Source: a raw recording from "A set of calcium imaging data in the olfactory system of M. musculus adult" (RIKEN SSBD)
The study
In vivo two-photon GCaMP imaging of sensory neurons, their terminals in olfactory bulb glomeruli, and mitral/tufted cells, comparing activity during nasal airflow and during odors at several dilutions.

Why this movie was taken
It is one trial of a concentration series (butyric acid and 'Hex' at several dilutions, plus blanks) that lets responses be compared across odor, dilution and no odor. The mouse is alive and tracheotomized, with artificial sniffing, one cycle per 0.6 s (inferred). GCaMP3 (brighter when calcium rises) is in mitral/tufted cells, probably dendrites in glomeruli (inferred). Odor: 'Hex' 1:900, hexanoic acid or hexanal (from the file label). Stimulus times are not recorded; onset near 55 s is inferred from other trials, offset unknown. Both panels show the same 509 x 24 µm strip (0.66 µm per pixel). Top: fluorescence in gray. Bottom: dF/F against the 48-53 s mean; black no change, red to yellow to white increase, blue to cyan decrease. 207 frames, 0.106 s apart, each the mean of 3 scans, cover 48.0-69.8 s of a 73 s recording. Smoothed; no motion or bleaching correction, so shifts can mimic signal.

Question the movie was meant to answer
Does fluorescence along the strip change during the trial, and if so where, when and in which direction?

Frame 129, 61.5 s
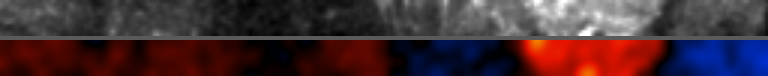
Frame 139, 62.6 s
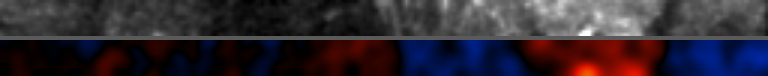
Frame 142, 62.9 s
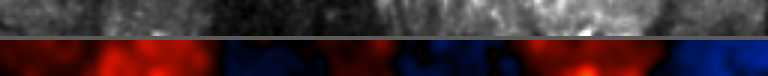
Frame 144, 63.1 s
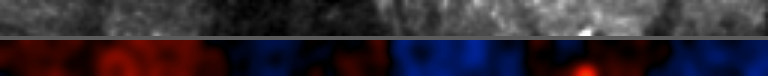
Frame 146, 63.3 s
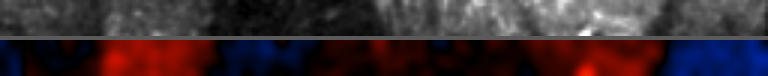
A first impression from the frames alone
Abrupt excitation of a whole glomerulus near the inferred odor end, after almost no response during the odor. Seen: the patch is only faintly raised through 61.2 s, then rises strongly by 61.5 s across its full width with sharp borders, pulses again at 62.3 s and is gone by 64.4 s. The notes report it at 1:8100 at about the same time and not in the blank. Inference: this could be rebound from inhibition, release from receptor antagonism or depolarization block as odor clears, or a response to a transient at valve closing. The near absence of an onset response in the same patch makes it a rather pure off response.

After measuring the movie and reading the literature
Brain smell relay brightens as odor leaves
In both of the two 'Hex' trials opened, one smell-processing unit in a mouse's olfactory bulb brightened for about two seconds near the time the odor should have been clearing, which looks like a known kind of "off" response, although a trial without odor shows a rise about half as large at the same time.

What the claim needs and could not get comes first: valve times, odor-duration changes, blank switching known to match, and imaging of the sensory input. The one available control, the blank, came out partly against it: the same patch steps up by 0.115 at 61.3 s without odor.

Each glomerulus gathers sensory input for one receptor, and mitral/tufted dendrites report it onward. Artificial sniffing drives a 0.6 s rhythm even without odor. Does one patch turn on as odor leaves?

The rise is real. In Hex 1:900 fluorescence goes from +0.02 to +0.53 between 61.33 and 61.65 s, pulses with the next three sniffs and is gone by 64.2 s. It recurs in 2 of 2 Hex trials, ranks first of 194 times in each, and appears in 10 of 10 blocks of the patch in each. The peak cycle means are 0.357 and 0.356. Motion is negligible, and averaging blurs only about one frame, so neither the display nor the excerpt made it.

Timing is inferred from butyric trials, where glomeruli switch on near 55.2 s and lose drive after a last full sniff peak near 61.4 s. If Hex trials share that schedule, the rise falls at odor removal, give or take a sniff. During the event the patch returns to its no-odor sniff phase with roughly twice the amplitude it had during odor. That favors a brief boost of the airflow rhythm.

Why it happens is untested. Rebound or disinhibition is the leading reading, at about 45%. Dips near onset exceed the blank's fluctuation in both trials, but at 1:900 the dip starts before the inferred onset, along with other patches, and by 59-61 s neither trial is suppressed. Two neighbors stay suppressed while this patch fires, so inhibition does not lift everywhere. A switching transient (22%) and a falling dose passing through an exciting window (20%) remain open. The half-size blank rise supports the first; equal peaks at ninefold different doses speak against the second. Butyric 1:8100 excites the patch at onset and gives no late step, so the event is not a general property of odor ending.

The kind of event is known. Glomerular OFF responses were counted in 2% of responding regions, with duration controls in cells (PMC3578271), and OFF mitral/tufted glomeruli suppressed during odor are described in PMC13066794. The source paper was not found. What is left is a sniff-resolved example from one patch, one mouse and two trials.

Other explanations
1. Valve, flow or pressure transient at switching, adding to or causing the rise, about 22% (raised after the check). For: the blank steps up in E by 0.115 at 61.3 s (96th percentile of its own times) and in A by 0.104 at 60.9 s. Against: Hex steps are about twice as large, blank B and D do not step, the blank reaches the same level at 59 s, and butyric 1:8100 gives none in E. Whether the blank had the same switching is unknown.
2. Washout through an exciting concentration window, about 20%. For: D and F still suppressed, weaker dose slightly earlier. Against: same peak size at a ninefold different dose; no clear excitation during the 1:8100 odor.
3. Chance fluctuation, about 5%. For: +0.3 spontaneous transient at 49.9 s in Hex 1:8100. Against: rank 1 of 194 in both trials at matching times.
4. Butyrate carry-over, about 3%. Against: D, far more butyrate-driven (+1.8 against +0.63), stays below baseline.
5. Release from depolarization block, about 3%. Against: no excitation at onset, same event at 1:8100.
6. Motion, focus, bleaching or smoothing, about 2%. Each frame averages 3 scans and residuals correlate over one frame only (lag 1 0.34, lag 2 -0.05), which can blur an edge by about 0.1 s but not make a 2 s rise.

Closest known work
Nearest: PMC13066794 (opened). Mouse mitral/tufted glomeruli (GCaMP6f) have separate ON and OFF groups; OFF-responding glomeruli are suppressed during odor, and rebound excitation after suppression is named. Same: a glomerular OFF response. Differs: here artificial sniffing, GCaMP3, two doses, sniff-resolved; suppression does not last to odor end. Left as new: only the sniff-by-sniff detail.
PMC3578271 (opened): OFF responses in 2% of 91 responding glomerular regions; OFF timing followed odor duration; 4 of 7 inhibited neurons rebounded. Differs: juxtaglomerular cells, with duration controls absent here.
PMC4219419 (opened): mitral cells occasionally show off-responses.
PMC3610170 (opened): in awake mice sniff bursts can mimic offset responses; artificial sniffing (inferred) makes that unlikely here.
PMC8059884 (opened): mitral/tufted suppression nearly always accompanies suppressed glutamate input, so the origin could lie in the input.
PMC11908152, PMC5890244, PMC7335155, PMC5719977 (opened): no matching OFF result in the passages searched.

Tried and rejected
Rejected as sufficient causes: saturation, duplicate frames, strip motion, global brightness change, temporal averaging, butyrate carry-over. The shift estimate failed in butyric 1:100 during the strong response and was not used.
'Pure off response' was rejected: an early dip, a climb, and excitation of the same patch by butyric 1:8100 (+0.77 cycle mean).
Absence from the blank was tested and came out partly against the claim.
Dropped from my first draft: 'all quarters rise' (only halves had been measured; now 10 of 10 blocks) and the idea that a clear neighbor drop accompanies the jump (F was already low).
Far-left patch A exceeds 0.25 near offset in 4 of 4 odor trials (0.26, 0.50, 0.28, 0.30), but the blank also shows 0.125 at 61.44 s, so A is weak support for odor dependence.

